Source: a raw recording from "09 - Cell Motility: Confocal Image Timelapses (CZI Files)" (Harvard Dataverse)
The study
Live cells carrying a constitutive red reporter were imaged hourly in hydrogels (3D culture inferred; cell type, species and gel composition not stated). Conditions are Control, Stiff and CondMed (inferred: untreated, gel stiffening, conditioned medium), each with three gels and three fields per gel, in four sessions.

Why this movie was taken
It is one of many recordings collected to track cell motility, not chosen for what it shows. It is Control, gel 1, field 3. Both panels show the same 639 µm field (10x/0.30, 1.07 µm/pixel). Left, grey: red reporter, maximum projection of 27 planes (nominal step 5.67 µm). Right: the same signal in red over brightfield, middle plane only, which the authors used to track gel drift. There are 9 frames, 1 h apart, labelled hours 37-45 (file clocks suggest about 2 h later); the meaning of hour 0 is unknown. Drift is uncorrected, so motion shared by the whole field is gel or stage drift. Cells can brighten or fade by changing depth, and the brightest parts saturate. Brightfield also shows objects outside the imaged depth, so lack of red does not mean lack of reporter. Large round outlines are unidentified.

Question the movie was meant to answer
Do reporter-carrying cells in a control hydrogel move or change shape over 8 h, once motion shared by the whole field is set aside?

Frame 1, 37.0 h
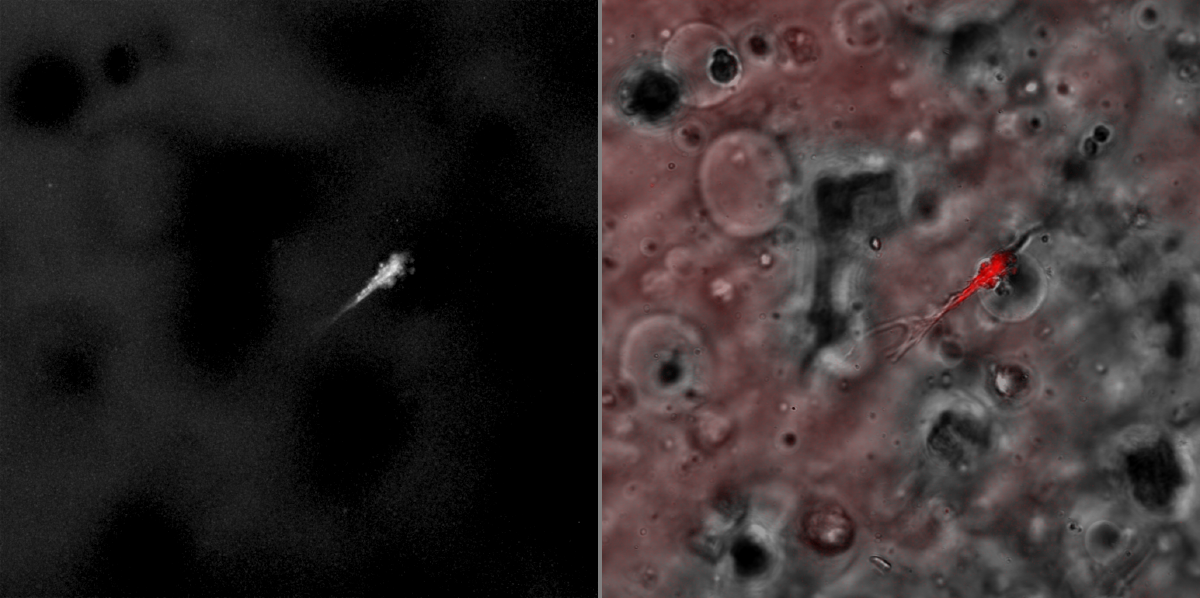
A single elongated cell, embedded in an untreated hydrogel, is polarised along one axis and gripping its surroundings through long processes. Its constitutive reporter fills a thick, lumpy body beside a large round outline of unknown identity, then tapers into a trunk; together they span roughly 120-140 µm. In brightfield the trunk continues into a fork of two fine branches, and a thin dark process leaves the opposite end of the body, giving about 200-260 µm tip to tip if all of these belong to the cell. The branches show little or no red, probably because they hold little cytoplasm or leave the focal plane.

In other 3D matrices, spindle-shaped cells of this kind extend actin- and microtubule-supported protrusions, attach through integrins, and pull with actomyosin; the body advances when one end holds and the other releases, often with matrix degradation or squeezing through gaps. The reporter marks the cell, not those molecules.

The hourly series asks whether this cell moves or remodels its processes relative to the gel, whose other objects serve as landmarks for drift. One frame cannot show which end leads, or whether the fork is an exploring front or a stretched rear. The spread shape suggests a living, adherent cell.

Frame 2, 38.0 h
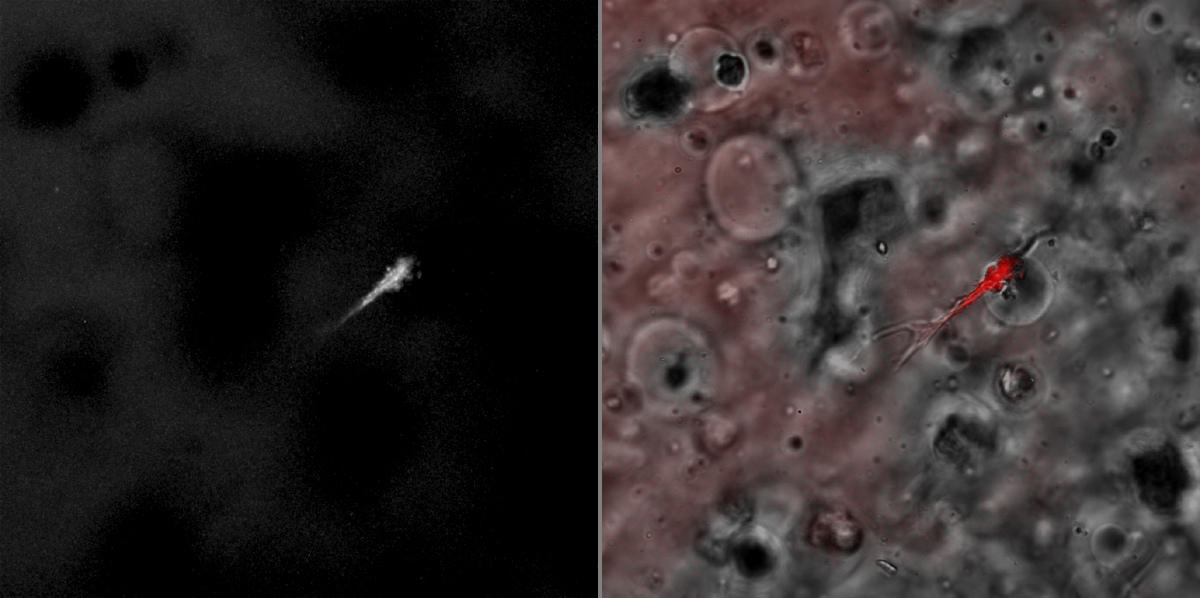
The cell body holds its place in the gel while one arm of the fork probably creeps outward. Body, round outline, opposite process and nearby particles all shift together by roughly 8 µm, so this is gel or stage drift rather than migration. Beyond that shared shift, the branch continuing the trunk's line, blunt and double-tipped an hour ago, now ends about 7-8 µm farther out, past a short side spur that stays put. The sideways branch shows no clear gain: a fine thread along its path beyond its visible end was already there an hour earlier. Reporter reaches about as far along the trunk as before.

Slow protrusion would explain this: in other 3D matrices, actin assembly at branch tips, supported by microtubules, lengthens processes (PMC6158345), while adhesions keep the body anchored. That makes the trunk-line branch a possible exploring front. A small focus change could bring more of its tip into the single brightfield plane, so the extension needs to persist. The opposite process neither lengthens nor releases, and the body shows no forward pull yet.

Near the cell, a compact object inside another round outline rearranges its internal bright and dark parts while the gel around it stays still. It may be a living, rounded cell, but it is unlabelled.

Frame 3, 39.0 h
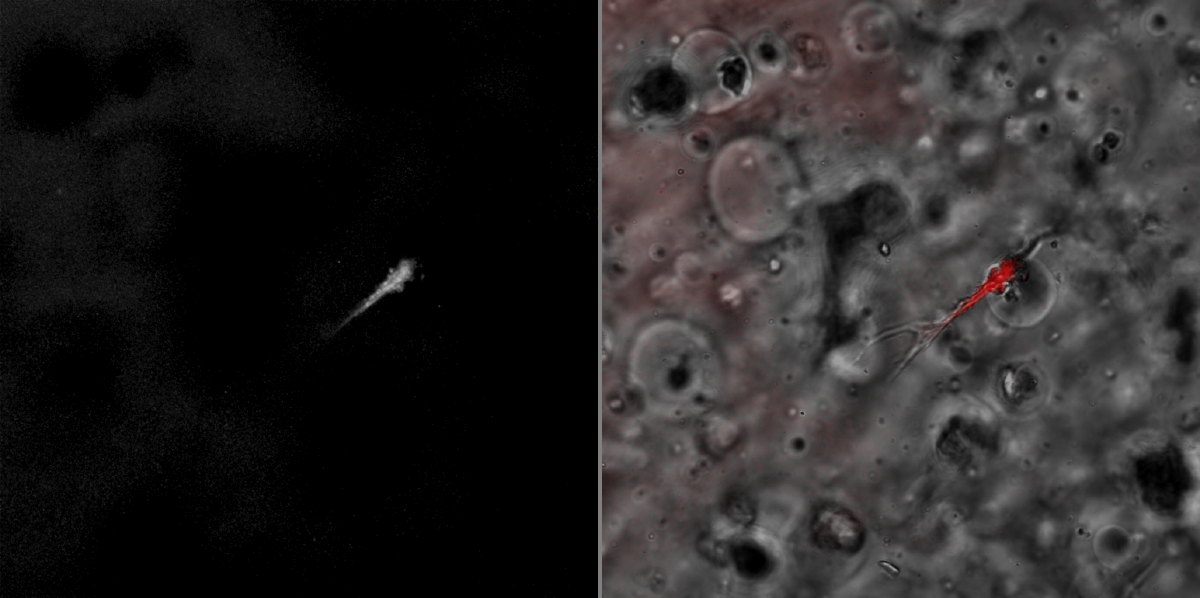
The cell still keeps its body anchored while one arm of the fork appears to reach farther into the gel. Body, round outline and opposite process move together by only about 3-4 µm, as do nearby particles, so drift accounts for their displacement. Against that shared shift, the branch continuing the trunk's line can be followed roughly 10 µm farther, though its new end is faint. The sideways branch shows more of its length against the bright halo beside it, but the fine thread beyond it has not moved, so contrast explains this better than growth.

A second hour of apparent lengthening in the same branch, past a side spur that stays fixed, favours slow protrusion over a one-off focus change, though a single brightfield plane cannot exclude tilt. Probably actin assembly at the tip outpaces retraction while adhesions hold the body; neither process is labelled here.

Most reporter stays in body and trunk. As the diffuse haze fades, a weak patch of reporter stands out at the base of the fork, good evidence that the fork belongs to this cell. The fading haze lies broadly outside the cell, so it is not evidence of the cell losing reporter.

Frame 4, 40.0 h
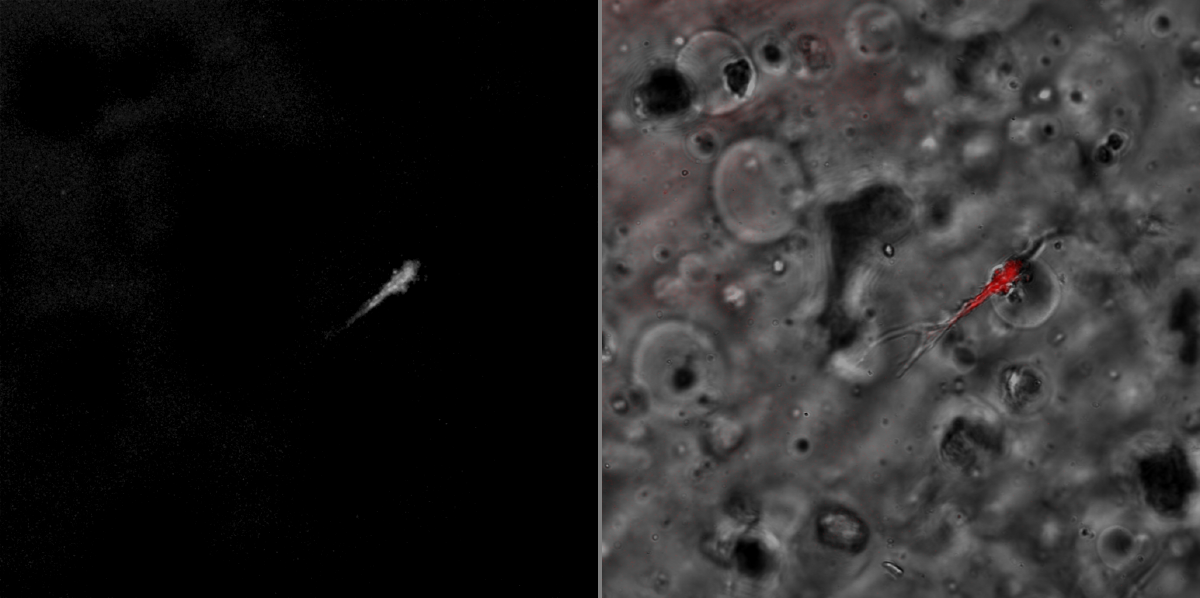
The cell appears to pause: its body stays anchored and the fork stops gaining ground. Body, round outline, fork point and nearby particles all shift together by about 4 µm, so drift explains their movement. The branch tips follow that same shift to within roughly 5 µm; the branch continuing the trunk's line looks crisper but no longer, and perhaps ends slightly nearer the body.

This weakens the idea of steady hourly protrusion. The earlier gains may have been a brief growth phase, or partly a change in which stretch of each branch lay in focus. In other 3D matrices, protrusions often alternate between extension, stalling and small retractions as actin assembly balances membrane tension and actomyosin pull. The persistent fork and opposite process suggest that both ends still hold, leaving no released rear to let the body advance. Reporter remains concentrated in body and trunk, with no sign of bulk cytoplasm flowing into either branch.

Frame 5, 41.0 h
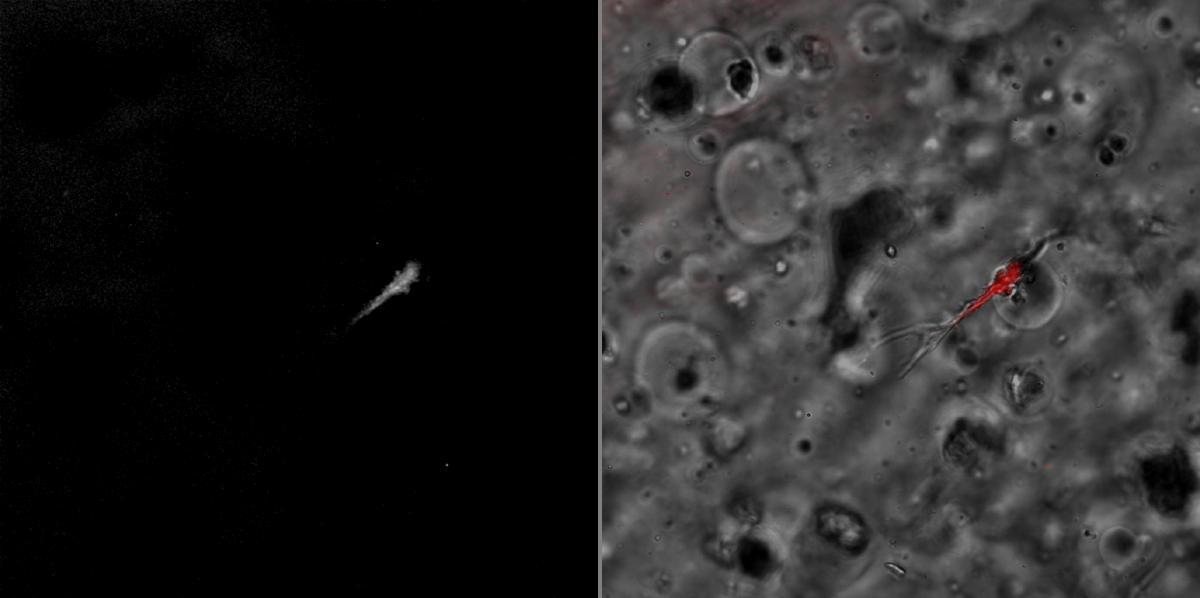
The cell stays stalled for a second hour, holding its stretched, forked shape without migrating. Body, round outline, fork, opposite process and nearby particles all shift together by about 3 µm, and both visible branch tips follow to within a few micrometres, so drift accounts for essentially all the movement.

Two quiet intervals make the early extension look like a short bout at most, or partly a focus effect. The branches also do not recoil, so they are probably still attached, with any protrusion and contractile pull roughly balanced. A stable gel track or confinement by the matrix could also keep the shape fixed; neither adhesion nor force is labelled.

Reporter in the far trunk is fainter in the projection, but the haze outside the cell dims too and the brightfield trunk is unchanged. Weaker signal collection or bleaching therefore explains this better than cytoplasm withdrawing toward the body.

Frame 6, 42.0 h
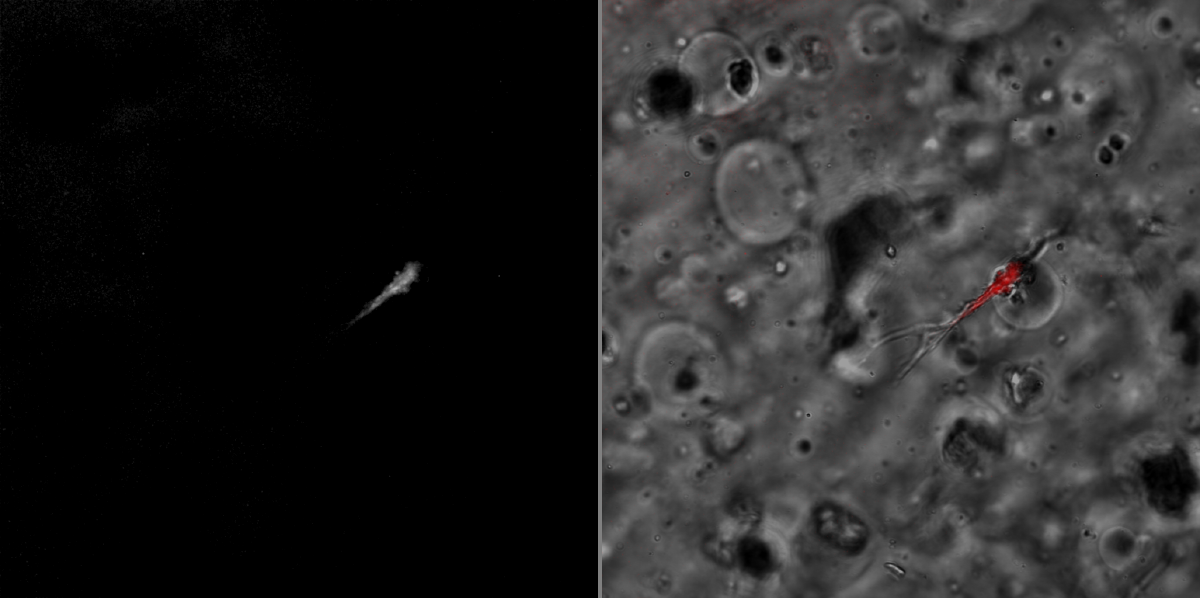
The cell remains anchored and stretched for a third quiet hour, and now the gel hardly drifts either, which makes this the cleanest test so far. Nearby particles move by less than about 1 µm. Body and fork stay with them to within 1 µm, so there is no measurable migration in the plane. Beyond the firm end of the branch continuing the trunk's line lies a faint extra 5 µm or so, too weak to count as renewed protrusion from a single brightfield plane.

Reporter signal stays low: the body is slightly dimmer, the far trunk no clearer, and the weak patch at the fork's base barely detectable. The brightfield body and trunk persist, and cells in other control gels of this session dim over the same hours, so a change in signal collection or bleaching fits better than cytoplasm leaving the trunk.

Most likely the processes still hold the matrix, with growth and contractile pull near balance, or a stable gel track keeps them in place. The large dark mass beyond the fork reshapes relative to the gel and now joins a dark arm reaching toward a neighbouring spot. It moves far more than the cell does, but it is unlabelled and out of focus, so it cannot be tied to this cell.

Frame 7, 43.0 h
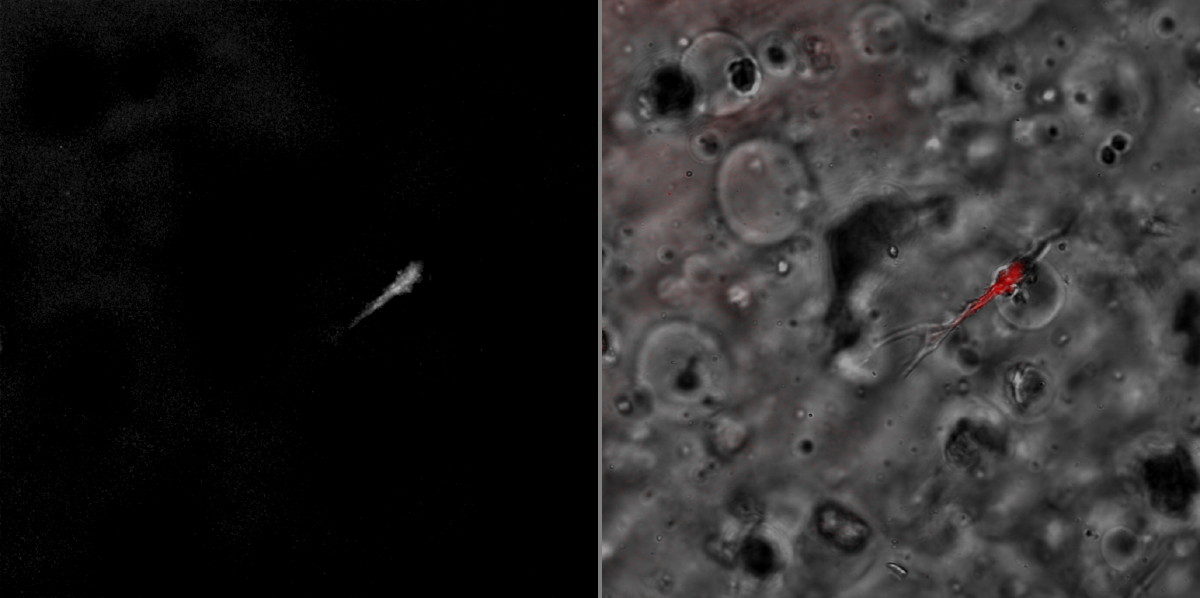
The cell stays anchored and stretched for a fourth quiet hour. Body, round outline and fork point shift with nearby particles by only about 2-3 µm. The branch continuing the trunk's line ends perhaps 4-5 µm nearer the fork, undoing the small possible gain of the last hour. That back-and-forth fits focus uncertainty, or minor extension and retraction around a steady length, rather than directed growth. Beyond the bend of the opposite process, a dark distal stretch that was faint before is now more distinct; its root has not moved, so a change in focus is as likely as growth.

The weak reporter patch at the fork's base stands out again, stronger than the gel beside it and in the same place as at 39-40 h. It therefore marks thin cytoplasm that was there before rather than a fresh inflow, and supports the fork belonging to this cell. Body and haze brighten in the same hour, so stronger signal collection is the likely reason. The bulk of the reporter stays in body and trunk. With both ends apparently still holding, the cell shows no release that would let its body advance.

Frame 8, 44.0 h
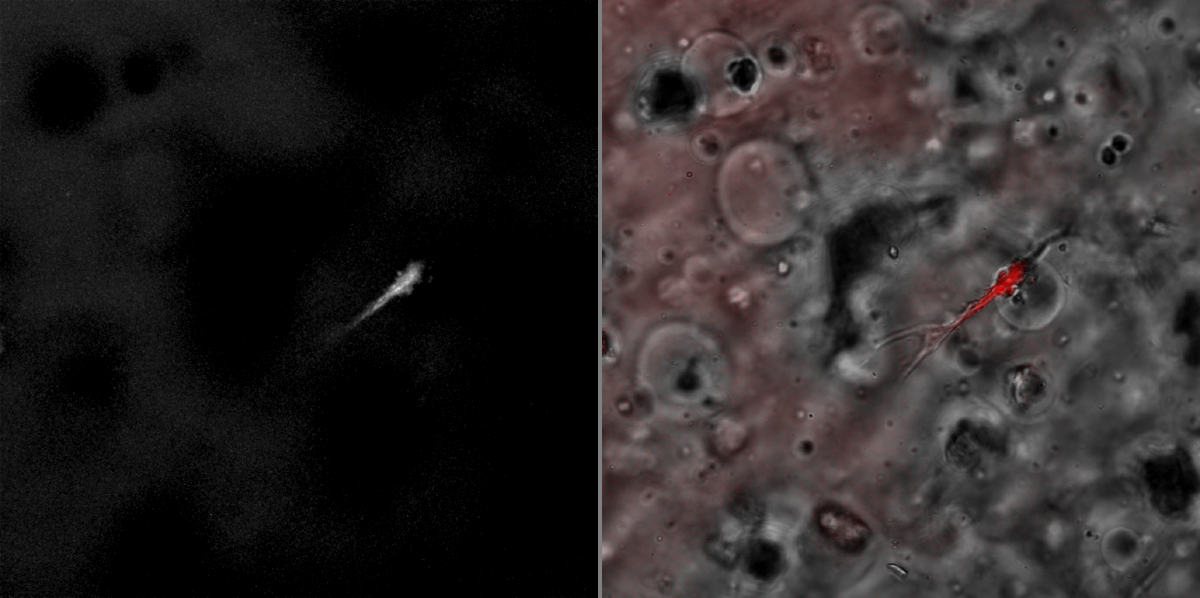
The cell stays anchored and stretched for a fifth quiet hour. Fork, opposite process and neighbouring particles keep their positions to within about 1-2 µm, so there is neither drift nor migration to explain, and neither branch clearly lengthens or recoils.

The body itself does change slightly. Its dark, granular lobe over the round outline becomes paler, while the outline's rim and the gel beside it look the same, so general illumination cannot account for it. The lobe carries only specks of reporter. It may be thinning, drawing back toward the main body, or leaving the focal plane; one brightfield plane cannot separate these.

Reporter at the fork's base is again stronger than in the gel on either side, though the haze is now rising too and slopes across the fork. This fits thin cytoplasm there, but does not show that cytoplasm has just flowed in: body and haze brighten together, as stronger collection would produce. The haze is interrupted where brightfield shows dark masses, including the one beyond the fork. These probably block or exclude the light, which says nothing about whether they are cells. The cell most likely still holds at both ends, with protrusion and contractile pull near balance.

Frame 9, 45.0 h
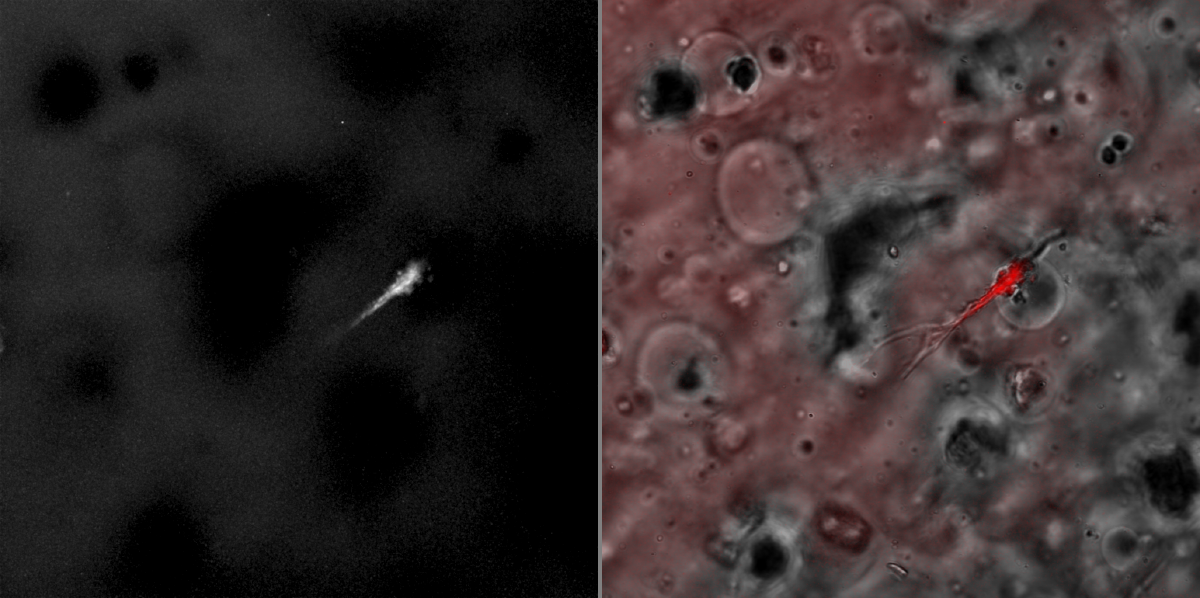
The cell ends the series anchored and stretched, as it spent most of it, with no measurable migration. Main body, fork and nearby particles again hold position to within about 1-2 µm, and neither branch tip clearly advances or recoils.

The dark lobe over the round outline pales further, leaving a loose network of fine texture there. Two consecutive hours in the same direction make a slow local change more likely, either withdrawal or thinning of that margin, though a gradual change in depth remains possible. The reporter-filled core keeps its outline. It looks brighter together with the surrounding haze, which signal collection explains better than contraction or new reporter.

Haze now tints the gel on one side of the fork almost as strongly as the fork itself, so this frame alone cannot show cytoplasm in the branches; continuity with the trunk and the earlier patch at the fork's base are the better evidence.

Over 8 h, the cell's candidate shape changes are the early lengthening of one branch and this late paling of one margin of the body. Persistent adhesion at both ends, or confinement by the matrix, probably keeps the body from advancing; the movie cannot separate these. One cell cannot represent the control condition.

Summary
One reporter-filled cell sits stretched in the gel, with a thick body, a trunk ending in two thin branches, and a process at the opposite end. In a degradable synthetic hydrogel, fibroblasts advance by extending a front, attaching, contracting the body and releasing the rear (PMC3857815). Here only the first step may have occurred.

From 37 to 39 h the branch continuing the trunk's line appeared to lengthen by 15-20 µm, then settled at about 10-13 µm beyond its first length, past a side spur that stayed fixed. The sideways branch did not measurably grow. From 40 to 45 h neither branch clearly advanced or recoiled, and the opposite process did not release. The main body stayed within about 1 µm of its landmarks; its displacement of about 20 µm is drift, most of it before 41 h. From 43 to 45 h the body's dark lobe over the round outline paled, possibly by thinning or drawing back.

The cell probably holds at both ends with protrusion and pull near balance, although confinement or a stable gel track would look the same. Reporter dimmed until 42 h and then recovered together with the haze. Cells in two other control fields, from another gel, did the same over the same hours, so this is signal collection rather than physiology.

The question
Partly answered. For this cell, net migration in the plane over 8 h is undetectable: at 37, 41 and 45 h its body keeps its place relative to the round outline and neighbouring particles. Depth movement is untested, because the projection hides it.

Shape change is small and less certain. Comparing 37 with 39 h suggests one branch lengthened, and 41 to 45 h shows that part of the gain persists. The body's dark area shrinks by roughly 30% between 41 and 45 h. A single brightfield plane cannot exclude tilt or refocusing in either case. The overall forked, elongated form is unchanged.

With one cell analysed and hourly sampling, the movie cannot say how control cells behave generally, or whether faster protrusion cycles occurred between frames. In another control gel, a branched cell also kept its body in place while its branch tips changed and a new branch appeared, so such behaviour is not unique to this cell.

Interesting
1. The body stays against the same round outline from 37 to 45 h, yet its margin over that outline pales at the end. The cell may adhere to the outline and be thinning or letting go there, or they may only overlap in projection. The paling is clear, its cause is not. High-resolution z-stacks with membrane and adhesion labelling would test this.

2. One branch seems to extend and then hold, while most reporter stays in body and trunk. Exploration may be uncoupled from body advance. In other 3D matrices, cells lacking caveolin-1 still extend protrusions but translocate their rear less and become longer (PMC6863396), so rear release is a plausible missing step. Confidence is moderate for extension and low for mechanism. Membrane and actin labels imaged every few minutes in 3D, traction measurements and cutting one branch would separate active holding from passive confinement.

3. The clearest changes relative to the gel are not in this cell. A large dark mass beyond the fork reshapes steadily and gains an arm by 42-43 h, and a compact object inside a nearby round outline rearranges internally, most between 37 and 38 h. Neither has been identified; the compact object could be a living cell without detectable reporter. Nuclear and viability stains with brightfield z-stacks would identify them.

4. A reporter-bright object inside a rounded, dark-centred body shows at the field margin from 43 to 45 h. In brightfield, drift carries this body into view beforehand. It could be a second cell; a wider field with a nuclear stain would tell.

